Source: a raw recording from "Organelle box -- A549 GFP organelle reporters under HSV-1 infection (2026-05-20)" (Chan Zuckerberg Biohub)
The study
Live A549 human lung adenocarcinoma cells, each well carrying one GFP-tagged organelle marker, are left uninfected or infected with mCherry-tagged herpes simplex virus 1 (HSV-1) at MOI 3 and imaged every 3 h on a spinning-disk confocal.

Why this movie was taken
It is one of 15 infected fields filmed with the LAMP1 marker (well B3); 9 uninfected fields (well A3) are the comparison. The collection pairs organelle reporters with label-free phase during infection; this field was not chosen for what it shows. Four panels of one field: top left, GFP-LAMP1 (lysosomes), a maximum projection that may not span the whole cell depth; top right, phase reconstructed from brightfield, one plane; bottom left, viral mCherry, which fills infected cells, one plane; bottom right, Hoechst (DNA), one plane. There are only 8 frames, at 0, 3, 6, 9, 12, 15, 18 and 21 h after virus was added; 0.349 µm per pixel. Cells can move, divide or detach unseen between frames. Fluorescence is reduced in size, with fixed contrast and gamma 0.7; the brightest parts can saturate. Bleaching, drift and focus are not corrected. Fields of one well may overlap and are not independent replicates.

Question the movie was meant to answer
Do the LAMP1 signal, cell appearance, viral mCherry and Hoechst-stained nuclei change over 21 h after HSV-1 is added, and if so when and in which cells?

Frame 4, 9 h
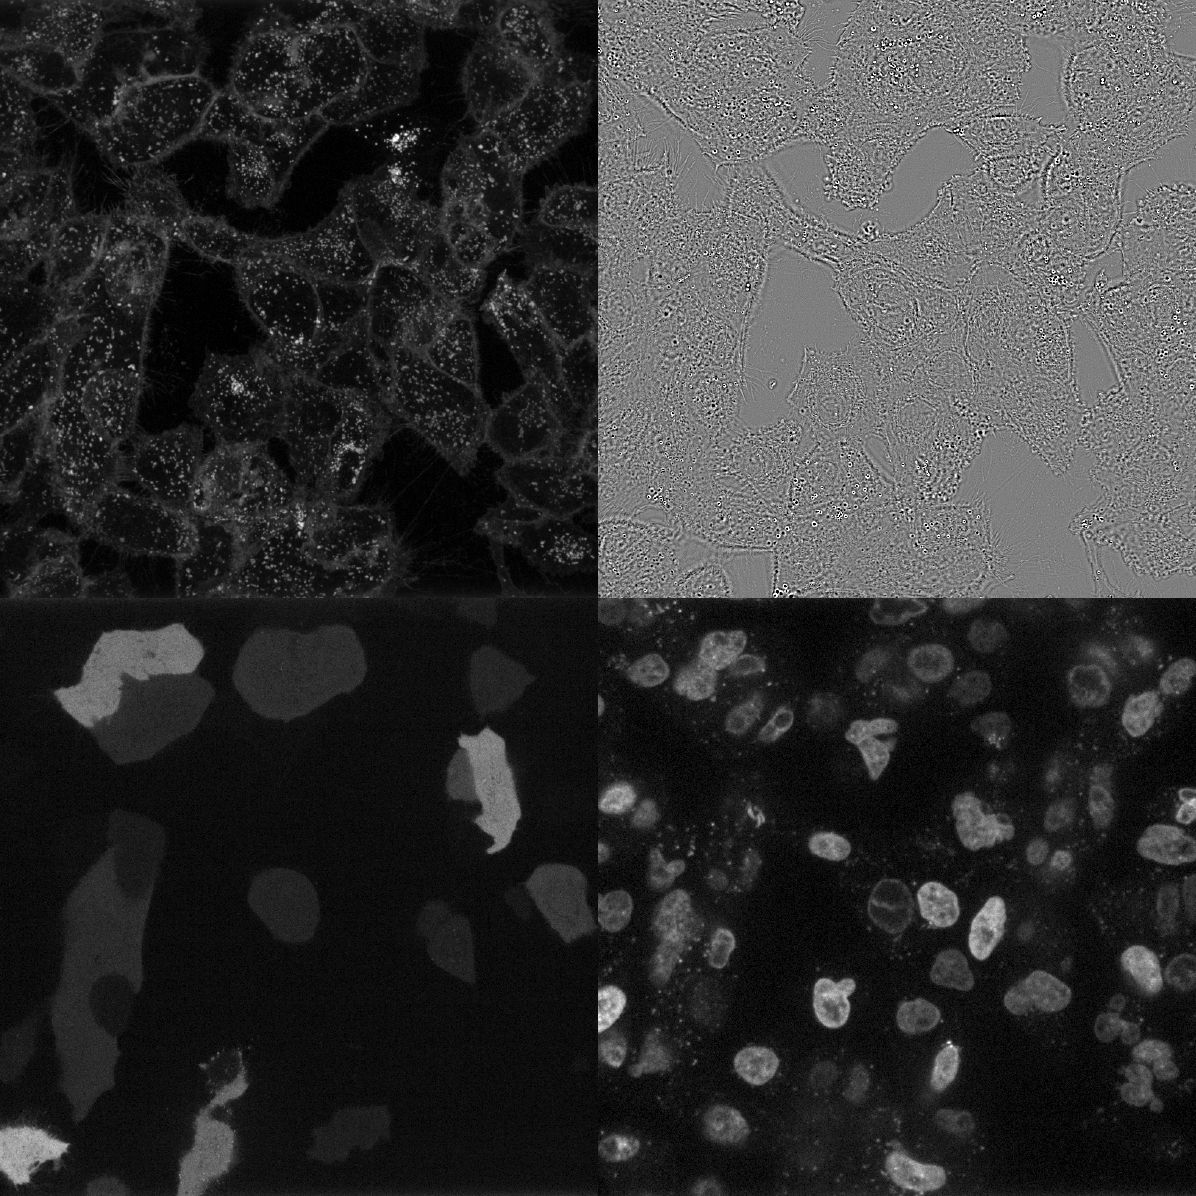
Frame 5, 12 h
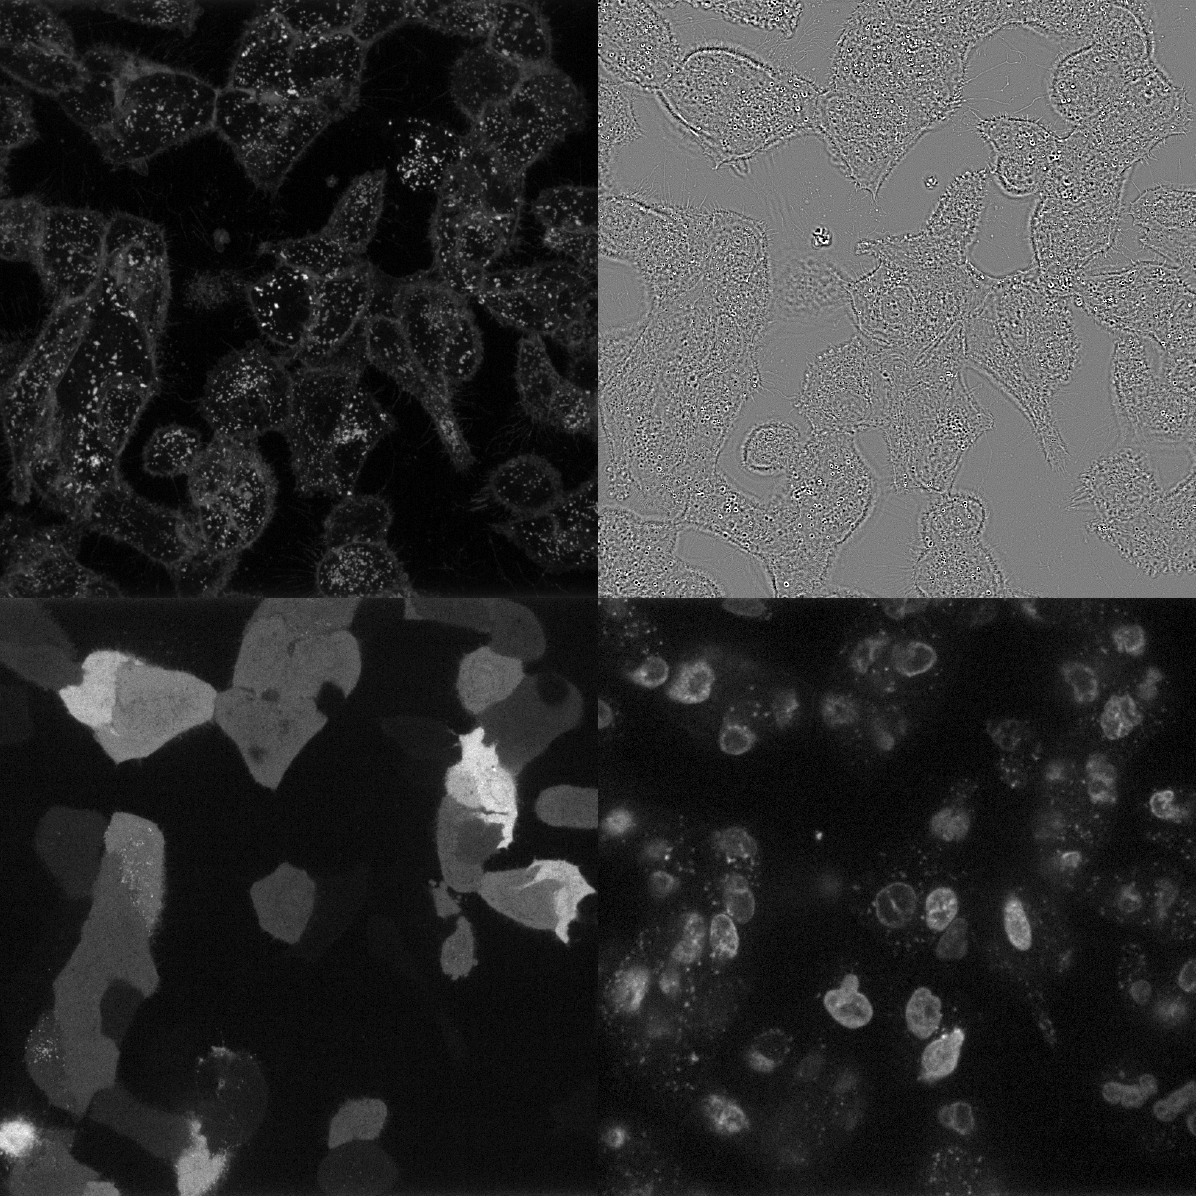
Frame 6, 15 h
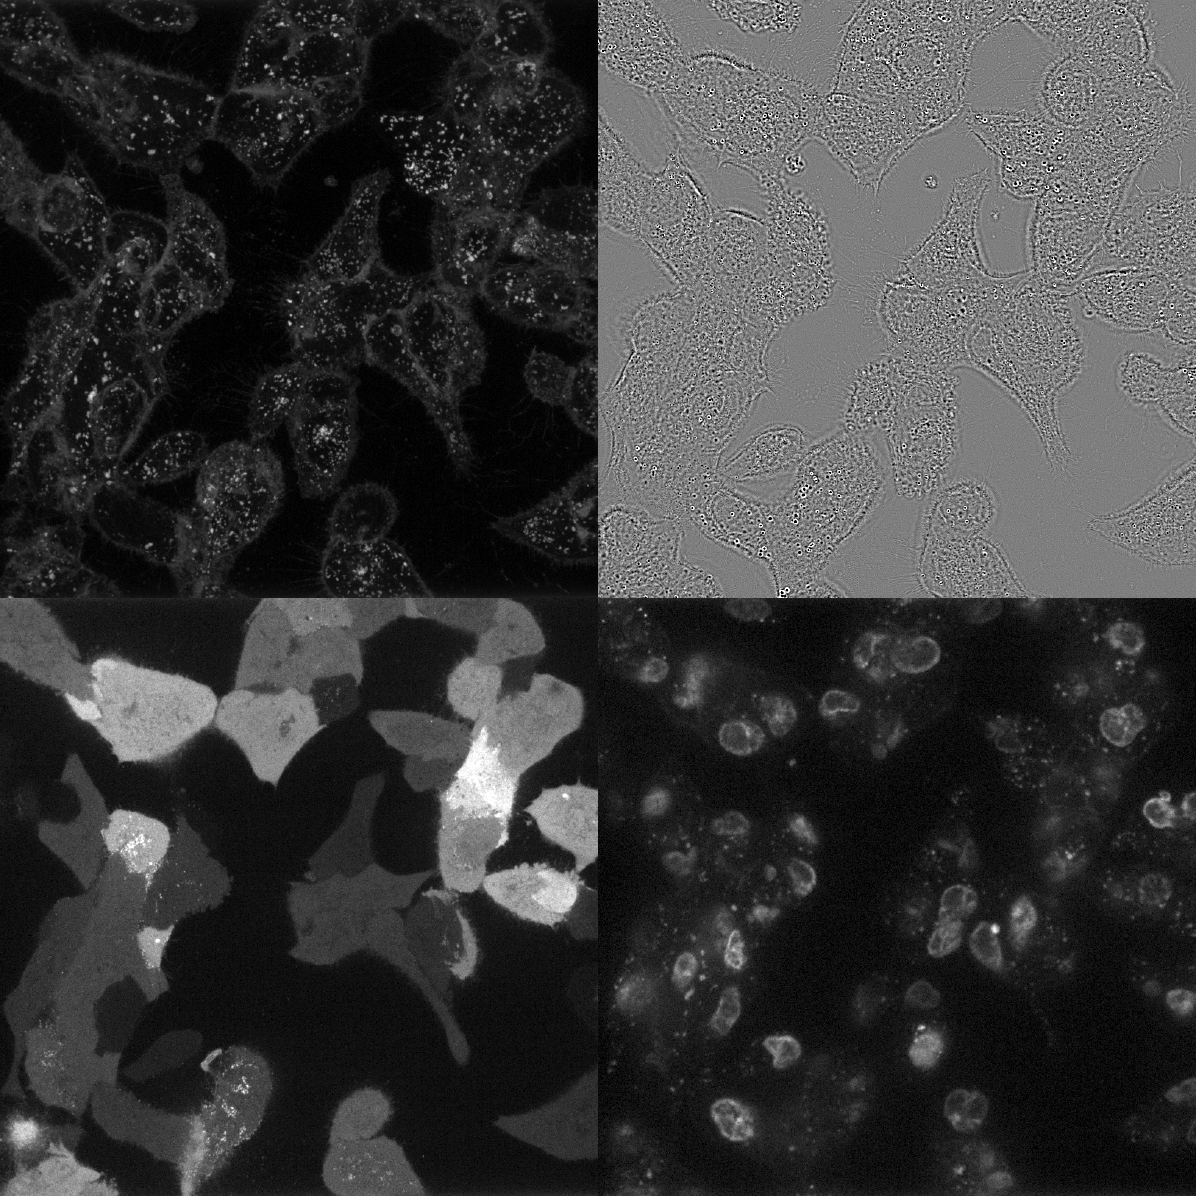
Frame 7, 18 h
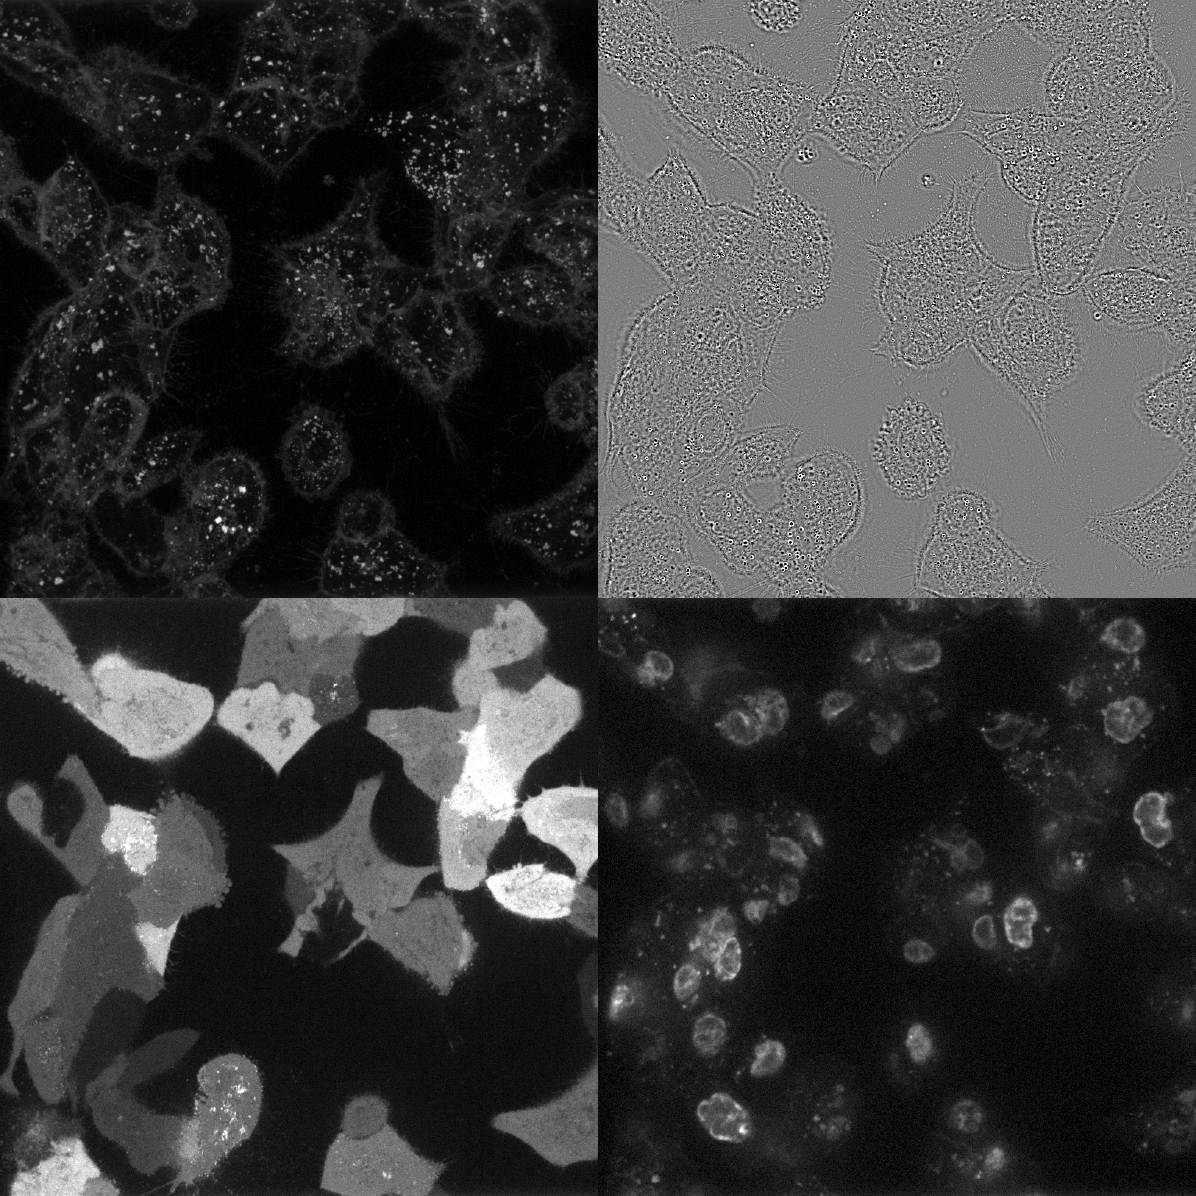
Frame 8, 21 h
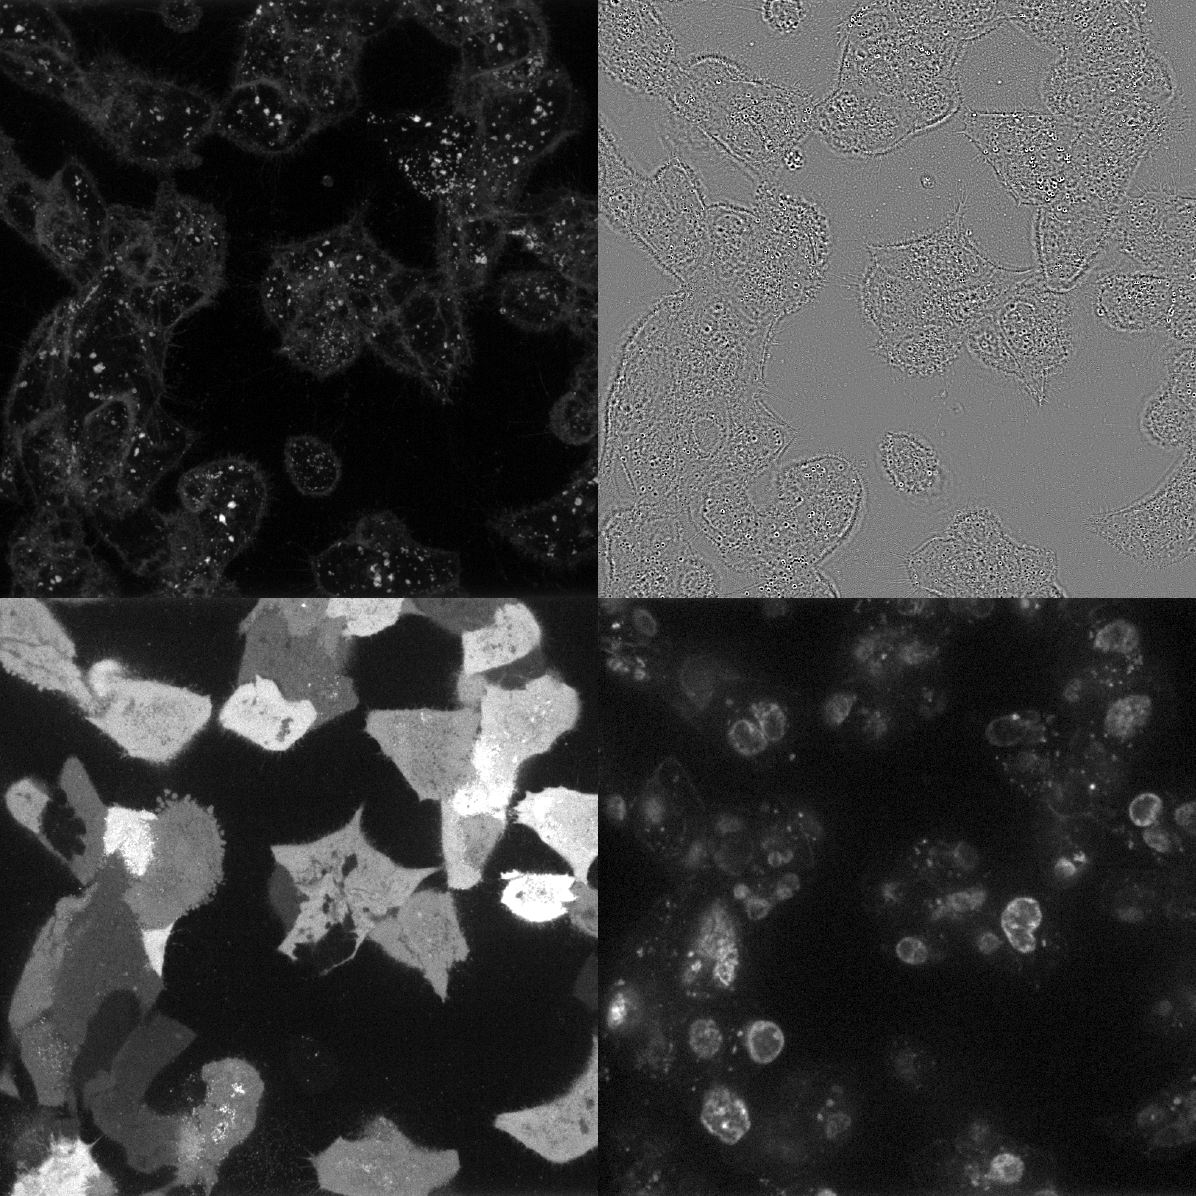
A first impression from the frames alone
Strongly infected cells are repeatedly seen as crescents or jagged bands around dimmer, rounder neighbours. The frames show the same geometry in at least three places. At 9 h a bright lower-left cell forms an hourglass and leaves a crescent and specks around a dark rounded neighbour. At 12 h a bright band flanks a dimmer right-hand cell, which at 15 h is an oval with a bright zone. At 15 h a bright crescent borders a dim oval beside the tailed cell, and by 18 h only a bright edge remains on a more evenly filled cell. The notes treat only the first as an event. One inference is that early high expressors lose cortical stiffness or adhesion and are deformed, overridden or partly engulfed by less infected neighbours, a form of mechanical competition. If the neighbour then fills, this contact could also be a route for virus or reporter transfer. Simple overlap in one optical plane could look the same.

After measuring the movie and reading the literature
Bright cells wrap dim cells only by chance
In four fields of herpes-infected lung cells, brightly infected cells curved around dimmer neighbours at 101 of 645 contacts and bulged into them at 100, so the striking crescents are real shapes but not a sign that strongly infected cells generally give way.

The two tests that would settle this come first. An mCherry z-stack, which would separate overlap from engulfment, does not exist: mCherry was recorded in one plane. The substitute, asking whether bright zones equal the sum of two overlapping neighbours, gave no excess over chance: 15% of 2,097 region triples against 14%. Overlap is therefore an inference here, and so is every rival.

What is seen is simpler. HSV-1 reporter cells light up at different times and strengths, and all three named sites show bright hourglasses, bands or crescents beside dim cells. Such shapes also occur in the three other infected fields opened, all from one well.

The directional claim, that strongly infected cells give way to less infected ones, is not supported. Of 645 bright/dim interfaces in four fields, the brighter partner wrapped at 101 and bulged at 100, mean 0.000 (95% CI -0.002 to 0.002). Dim partners were not more compact. The main movie leans toward wrapping (37 against 24 of 194) with a CI including zero, and 9 h has only 15 interfaces. Repeated cells make these intervals too narrow.

Could slicing produce the pieces? Yes: a single plane through stacked cells can show one cell as two patches. Of five cells measured this way, two had matched pieces brightening together, one matched without brightening, one was comparable only once, and one, the reader's lower-left cell, diverged. Random bright pairs match as closely in 17% of cases. So slicing fits two cells and is not shown for the rest. LAMP1 outlines are maximum projections and may place structures from different depths together.

Transfer is unresolved. Dim cells touching bright ones gained less overall (0.59 against 1.12, p=0.08), but more in three of four intervals. Three striking cells carry mCherry specks; in the one tested these do not coincide with LAMP1, and specks are not consistently denser near bright cells.

The nearest paper opened, PMC9257086, shows softened Listeria-infected cells squeezed out by neighbours. PMC5215335 shows HSV-1 proteins that hold infected cells attached. They make mechanical competition plausible, but stiffness and adhesion were not measured here. Nothing new is established.

Conclusion: real individual shapes, no general pattern in the four fields measured. Ordinary packing and stacking is the best explanation (about 65%), with single cases of displacement or uptake left open. Low interest.

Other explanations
1. Mechanical competition, infected cells softened, squeezed or overridden (about 15% as a general rule; single cases open). For: some bright cells are narrowed or cut at 9-15 h; main-movie and low-contrast counts lean to wrapping (37/24, 38/23). Against: no bias over 645 interfaces or at contrast >3.5x. Stiffness and adhesion unmeasured.
2. Engulfment or fragment uptake by neighbours (about 10%). For: 3 striking cells with specks, and the lower-left pieces diverge in brightness as detached fragments might. Against: specks do not coincide with LAMP1 in the one cell tested (r -0.11 to 0.06, 9-21 h), weak because LAMP1 is a projection; speck density at 6-30 px from bright cells exceeds that beyond 60 px in 7 of 12 field-times, by a check, not a consistent enrichment.
3. Virus or reporter transfer by contact (about 5%). Touching dim cells gained log2 0.59 per 3 h (n=75), others 1.12 (n=54), p=0.08, confounded by time: touching cells gained more at 9 h (2.59 vs 1.93, n=5, 19), 12 h (1.72 vs 1.40) and 18 h (0.24 vs 0.18), less at 15 h (0.59 vs 0.92). This neither shows nor excludes transfer.
4. Fusion (<5%): sharp brightness steps persist over frames; no membrane test.
5. Saturation or bleed-through as cause of the shapes: rejected.

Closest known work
Nearest opened: PMC9257086 (passages). Listeria-infected MDCK cells, softer and less contractile, are squeezed and extruded by uninfected neighbours. Same idea of infected losers; differs in bacterium, collective mounds at about 24 h, measured mechanics. PMC5215335 (opened, passages): HSV-1 pUL7-pUL51 stabilises focal adhesions, and mutant-infected cells round up faster; no neighbour geometry in passages read.
Not opened, abstracts only: PMC10066035 (enterovirus A71-infected cell extrusion); PMC8979454 (HPV16 E6 cells undermine neighbours); PMC8074074 (H5N1 transfer by trogocytosis); PMC5505699 (mitotic entosis).
Left as new: nothing established; only a null result on bright/dim geometry in four fields.

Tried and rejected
First concavity run counted background halos as partners and gave one field a slight bulging bias (-0.007); replaced by stricter regions in a check. A check returned nothing. Additivity: no excess over chance. Two-piece matching: 2 of 5 cells matched and rising, 1 matched without rising, 1 comparable once, 1 diverging; I chose cells and points by eye, and the field 11 lower point at 18 h (261 against 730) lay on the dim cell, so it is not counted. Specks: no LAMP1 coincidence in one cell, no consistent enrichment near bright cells, with 55-78 false specks per control frame. Dim-cell filling by contact: inconclusive, time-confounded.

